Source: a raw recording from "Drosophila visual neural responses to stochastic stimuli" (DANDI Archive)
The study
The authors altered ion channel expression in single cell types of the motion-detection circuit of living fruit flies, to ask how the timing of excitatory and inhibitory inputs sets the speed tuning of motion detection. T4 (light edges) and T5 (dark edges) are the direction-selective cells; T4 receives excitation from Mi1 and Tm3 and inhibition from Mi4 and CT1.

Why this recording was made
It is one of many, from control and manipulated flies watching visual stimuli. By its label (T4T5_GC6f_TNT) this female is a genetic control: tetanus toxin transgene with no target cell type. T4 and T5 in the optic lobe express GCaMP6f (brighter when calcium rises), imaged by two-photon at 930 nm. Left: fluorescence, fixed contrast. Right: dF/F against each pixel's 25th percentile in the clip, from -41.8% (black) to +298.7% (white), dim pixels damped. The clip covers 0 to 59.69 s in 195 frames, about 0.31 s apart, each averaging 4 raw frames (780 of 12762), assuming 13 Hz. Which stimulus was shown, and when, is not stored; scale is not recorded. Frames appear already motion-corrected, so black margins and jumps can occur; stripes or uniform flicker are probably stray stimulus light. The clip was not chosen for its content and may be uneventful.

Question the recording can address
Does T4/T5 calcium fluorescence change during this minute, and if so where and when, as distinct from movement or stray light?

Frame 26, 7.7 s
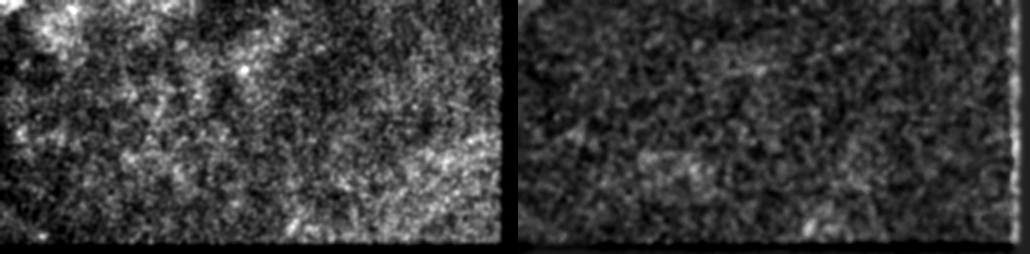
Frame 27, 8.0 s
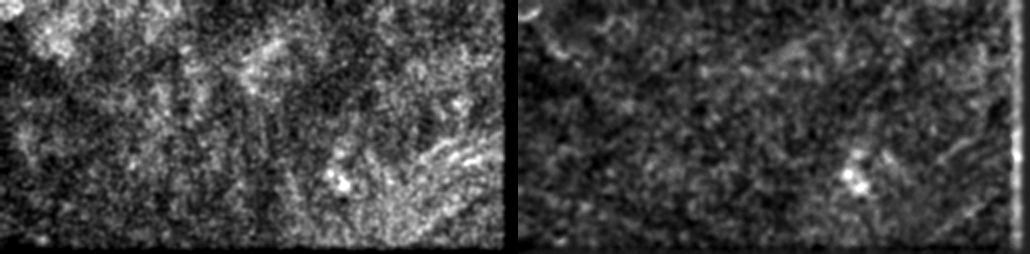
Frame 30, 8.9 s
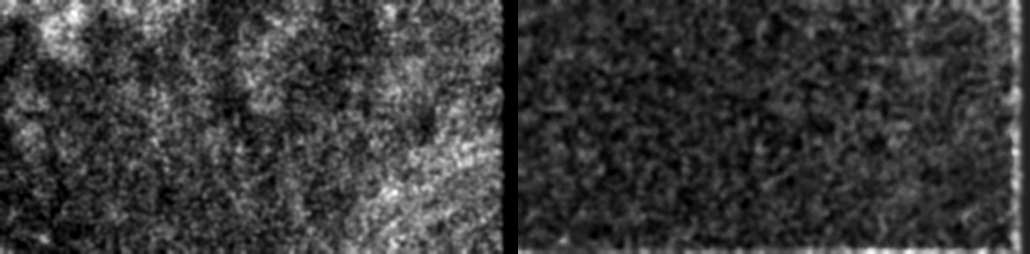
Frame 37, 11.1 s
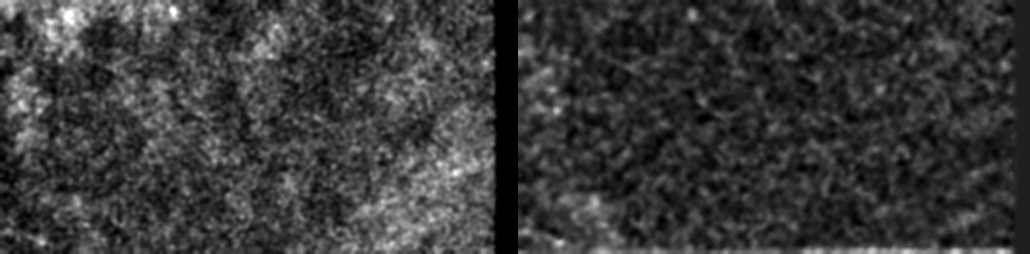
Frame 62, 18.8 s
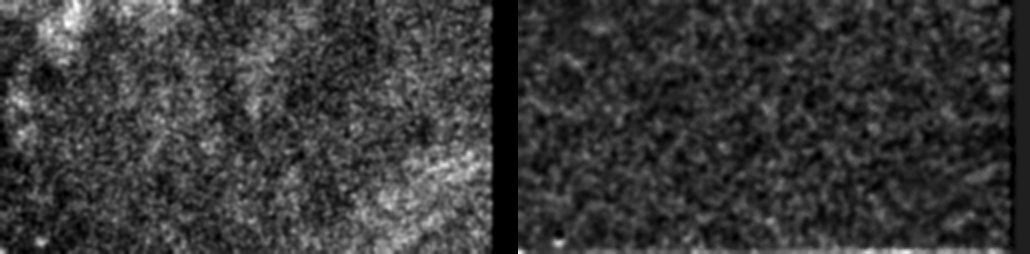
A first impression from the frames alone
The two 'paths' may be one ordered circuit of activity, repeated three times with a fixed lag. Seen: each time the cluster beside the bundle lights (8.0, 32.3, 56.6 s), far-edge sites follow (8.3, about 33, weakly 57.2-57.8 s). Sites on the opposite side of the field then light 2.8-3.4 s after the cluster (11.1-11.4, 35.7, 59.4-59.7 s). In the second pass, patches along the far edge (33.8-34.2 s) and between the bright corner and the centre (34.8 s) bridge the two, so activity goes round the field in one sense. The notes linked 35.7 s only to 48.0 s and called the end-of-clip sites unrepeated. The opposite-side sites are neighbours, not always identical. Knowledge: T4/T5 are retinotopic. Inference: one stimulus sequence drives successive retinotopic positions, by a moving object or by edges shown in a fixed order of directions. The long quiet periods also begin at the same point of the cycle (about 12 and 36.5 s).

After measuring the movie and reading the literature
Fly motion cells fire in repeats, not a loop
One patch of a fly's motion-sensing cells lit up three times, 24.3 seconds apart, and patches on the far side followed each time, but the order differed between repeats, so replayed visual stimuli are a better guess than one loop of activity.

T4 and T5 cells report local motion, and neighbouring cells view neighbouring points in space. A stimulus crossing the eye should therefore light their neuropil patch by patch. The first reader proposed one ordered circuit of activity, run three times with a fixed lag. The test that would settle this, folding the whole recording against the stimulus log, cannot be run: only 780 of 12,762 raw frames and no log are available.

The tests that could be run count against a single circuit. Patches bridging the far edge to the opposite side fire in one of three passes. The edge site that leads the cluster by one frame in passes 1 and 2 leads by ten in pass 3. The opposite-side patches of pass 2 match neither of the other passes. The opposite side also fires at its strongest, at frame 157, with no cluster event near it.

The components are real. Events are local, with 152 positive blobs and no negative ones at the same threshold. The bundle cluster peaks in three of three passes, exactly 24.3 s apart; far-side sites follow, weakly at one of them in pass 3; and some opposite-side patch follows about 3 s after the cluster each time. That last coincidence occurs in 5 of 195 circular shifts.

I favour a replayed visual script. The best repeat lag is 158 frames here and 157-161 in three of five other movies, and two of 15 pairs of flies are in step from clip start. The evidence is limited. Alone, this movie's 158-frame repeat is not significant (0.288), half of it comes from one frame, and only 37 frame pairs overlap; one of the other movies is clearly significant. Two movies lack the repeat, and 13 pairs are not clearly in step. Stimulus cause, edges and T4 versus T5 are untested.

Averaging four raw frames limits timing to about 0.31 s and could merge quick successive events, but it cannot create a 24 s spacing. Excerpting matters more: it cuts the third pass short and leaves few pairs at long lags. This is a single plane, so patches outside it are missed, and movement or focus probably adds to frames 27-28.

Published practice fits: T4/T5 sessions elsewhere begin with light and dark edges in four directions, and these cells are retinotopic. The source paper could not be opened. The observation is partly right, the single circuit is not supported, and little is left as new.

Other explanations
1. One object or wave circling the field in one sense, three times. For: pass 2 chains from (149,110) and (167,82) through (195,9), (105,18) and (88,62) to (46,79). Against: bridge in 1 of 3 passes, edge site 10 frames early in pass 3, different opposite-side patches in pass 2, opposite side alone at 157. Probability 0.05.
2. Spontaneous activity with chance repeats. For: no log, weak single-movie significance, few recurring events. Against: lags shared between flies and two pairs in step. Probability 0.06.
3. Brain movement or focus. For: margin jumps at 25-27 and 105-106 and a poorer static match at 27. Against: residual shift at most 1 px, weak margin correlation, and a strong 157-frame repeat in rec_15982536, whose shift SD is at most 0.12 px. Probability 0.03 as main cause.
4. Stray stimulus light. Against: events are blobs at tissue sites, not stripes or uniform flicker. Probability 0.01.

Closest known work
Nearest: PMC13211874 (opened, passages). T4/T5 recordings always started with ON and OFF edges moving in four directions, crossing the screen at 20 deg/s, to select axon terminals. Same: cells, and a stimulus that would light retinotopic sites in turn at the start of a session. Differs: not the source study, and the passages read show no whole-field sequence.

PMC8769539 (opened, passages): GCaMP6f in T4/T5 terminals, ON and OFF edges in eight directions, retinotopic organisation and a topographic map of tuning. Differs: direction tuning, not the order of sites.

PMC12488493 (opened, passages): retinotopy preserved along the motion pathway to T4. Premise only.

PMC5047565 and PMC5582866 (not opened; abstracts): topographic lobula plate map; four direction subtypes. Background.

Left as new: nothing beyond the description of this clip.

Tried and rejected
- Continuous phase gradient: peak-time maps show a chain only in pass 2.
- A first frame-matching run returned only undefined values and was repeated with a correction.
- Passes 1 and 3 sharing an opposite-side map: r=0.37 exceeded a null of all windows (95th percentile 0.277), but the stricter null of active windows (0.43) is not passed. I no longer claim it.
- The 158-frame cycle as proven in this movie: not significant alone.
- Quiet periods at a fixed cycle point: strong activity ends after frame 38 and about 119, but the next frames above 150 active pixels are 95 and 155, so the spells differ in length.
- Movement or focus as main cause.

